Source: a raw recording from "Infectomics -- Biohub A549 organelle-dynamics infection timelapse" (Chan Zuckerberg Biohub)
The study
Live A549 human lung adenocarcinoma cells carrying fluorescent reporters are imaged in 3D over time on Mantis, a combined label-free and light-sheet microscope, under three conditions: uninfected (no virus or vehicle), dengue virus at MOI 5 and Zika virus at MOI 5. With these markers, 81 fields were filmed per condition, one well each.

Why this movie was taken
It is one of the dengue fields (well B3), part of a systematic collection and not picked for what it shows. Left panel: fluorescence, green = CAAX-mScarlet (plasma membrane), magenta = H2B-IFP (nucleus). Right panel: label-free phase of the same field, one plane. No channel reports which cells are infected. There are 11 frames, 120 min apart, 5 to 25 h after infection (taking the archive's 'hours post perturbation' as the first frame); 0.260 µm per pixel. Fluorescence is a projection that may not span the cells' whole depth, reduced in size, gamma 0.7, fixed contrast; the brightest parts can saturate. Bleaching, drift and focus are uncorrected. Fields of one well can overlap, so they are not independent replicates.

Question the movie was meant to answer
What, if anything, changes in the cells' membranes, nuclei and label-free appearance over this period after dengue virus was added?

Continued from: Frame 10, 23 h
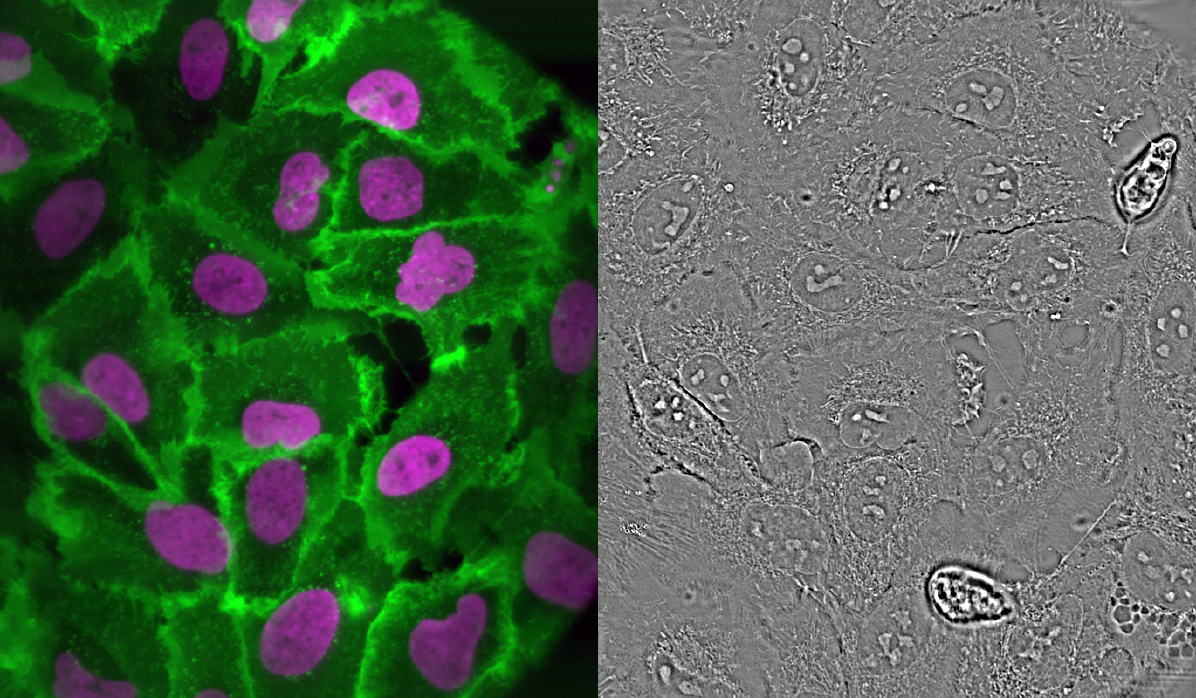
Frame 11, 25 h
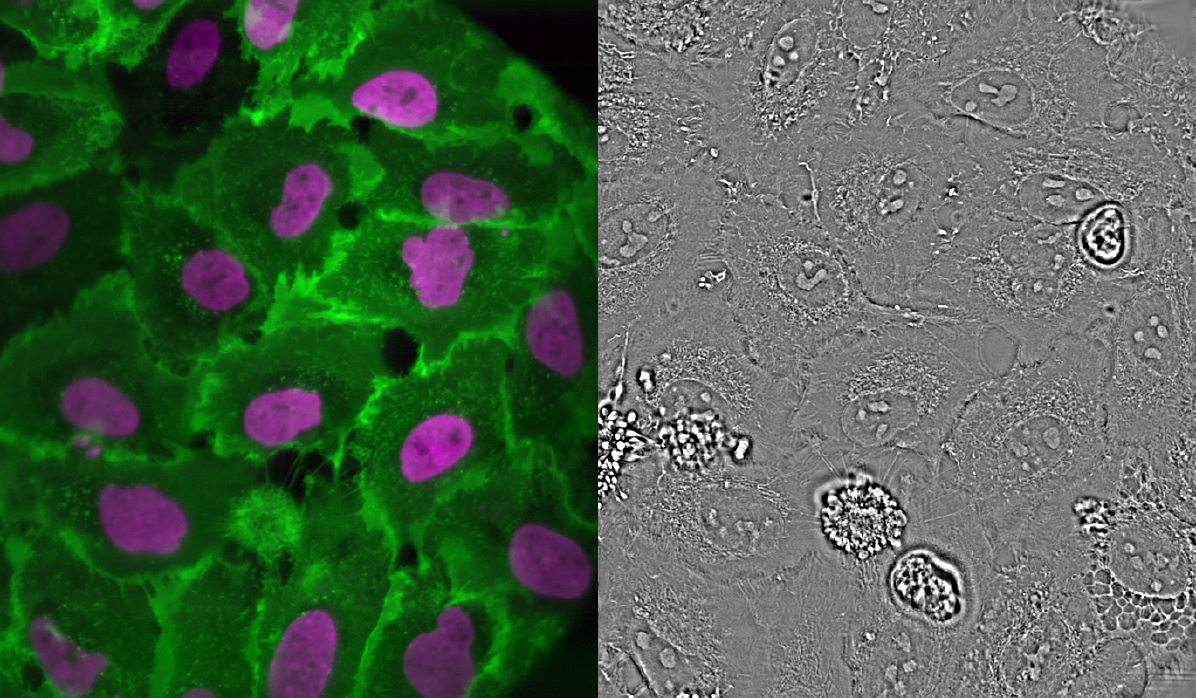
Cell loss continues. The contracted spindle cell at the left has probably died by apoptosis: its nucleus is gone, leaving tiny H2B specks and granular phase clusters resembling apoptotic fragments beside an intact neighbouring nucleus. In the centre, the cell whose oval nucleus had long lain against the former central pair has rounded up, leaving retraction fibres across a gap and a fringed CAAX rosette without H2B. Its knobbly, granular phase surface favours death with blebbing, but mitosis with chromatin outside the projected depth remains possible, as at 9 h.

At the lower right, vesicles now form a foam around an intact nucleus with nucleoli, favouring cytoplasmic vacuoles over overlying blebs. They could be swollen ER or endosomes. Zika virus causes extensive vacuolation, with expanded ER, in human myoblasts [PMC7508361], but other stresses can also make cells vacuolate.

Survivors still repair the sheet: the right-central opening has shrunk to a round hole, and the recent daughter's waisted nucleus has eased into a bean shape. Injury here thus appears late and cell by cell. Three uninfected fields, all from one well, show no comparable granular corpses by 25 h, which strengthens the link to dengue without proving it.

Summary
A549 cells form a living, motile sheet. They spread and crawl into gaps, exchange neighbours, divide, and re-cover ground when cells are lost. From 5 to 7 h the sheet closed most of its openings. One cell rounded and pinched at 9 h, and by 11 h two daughters with re-formed nuclei lay in its place. Another cell showed a condensed chromosome bar at 15 h, with two nuclei there by 17 h. A third nucleus coarsened from 19 to 21 h and was replaced by two by 23 h. Crowded nuclei repeatedly pinched and relaxed.

Injury became evident late in this field. One cell, whose nucleus had been lobed since 5 h, had probably died by 21 h, a second by 23 h and a third by 25 h, leaving shrunken granular bodies or fragments and H2B specks or beads. A fourth had rounded by 25 h, its fate unclear. One cell filled with vacuoles from 23 h. Survivors kept spreading into the openings, and most nuclei retained clear nucleoli.

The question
The movie answers partly. It shows what changed, but not alone that dengue changed it. From 5 to 19 h, membranes, nuclei and phase texture changed mainly through migration, crowding and division. At 21 to 25 h, membrane crumpled, retracted or formed a rosette at affected cells; H2B fragmented or was lost; and phase revealed granular corpses and foamy cytoplasm. Most cells remained spread with intact nuclei.

Comparison fields help. Three uninfected fields also migrate, divide and carry lobed nuclei, but show no unmistakable granular corpses with fragmented chromatin by 25 h. Two other fields of the dengue well do contain granular corpses, in one of them already by 9 h, so "late" describes this field, not the whole well. This favours an effect of dengue, but each condition was seen in only one well, fields may overlap, and no marker identifies infected cells. H2B dims about as much without virus, so its general fading is not a dengue effect and is probably bleaching or focus.

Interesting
1. Around an intact nucleus, one cell develops a foam of round vacuoles (23 to 25 h). A similar lattice appears in a second dengue field; uninfected fields show only a compact droplet cluster or a single large vacuole. These could be swollen endosomes, lysosomes or ER. Vacuolation is fairly certain; its viral cause is not. ER and LAMP1 markers with staining for dengue NS3 or double-stranded RNA would test this, alongside uninfected wells.

2. Some nuclei pinch and recover, while that of the upper central-pair cell, already notched at 9 h, stays lobed or scalloped to 25 h, and the nucleus lobed from 5 h belonged to the first cell to die. Reversibility suggests mechanical squeezing; persistence could mean weak lamina or a segregation error. Lobed nuclei in uninfected fields argue against infection as the cause. Full-depth imaging, lamin staining and myosin inhibition could separate these, and tracking many cells could show whether lobed nuclei predict death.

3. Deaths are staggered, and neighbours cover the exposed substrate within hours, so confluence could hide early cell loss. Repair is clear; whether deaths are infection-driven or promoted by nearby dying cells is a guess. Tracking caspase activity with a live dengue reporter across infected and control fields, comparing neighbours with distant cells, would test it.

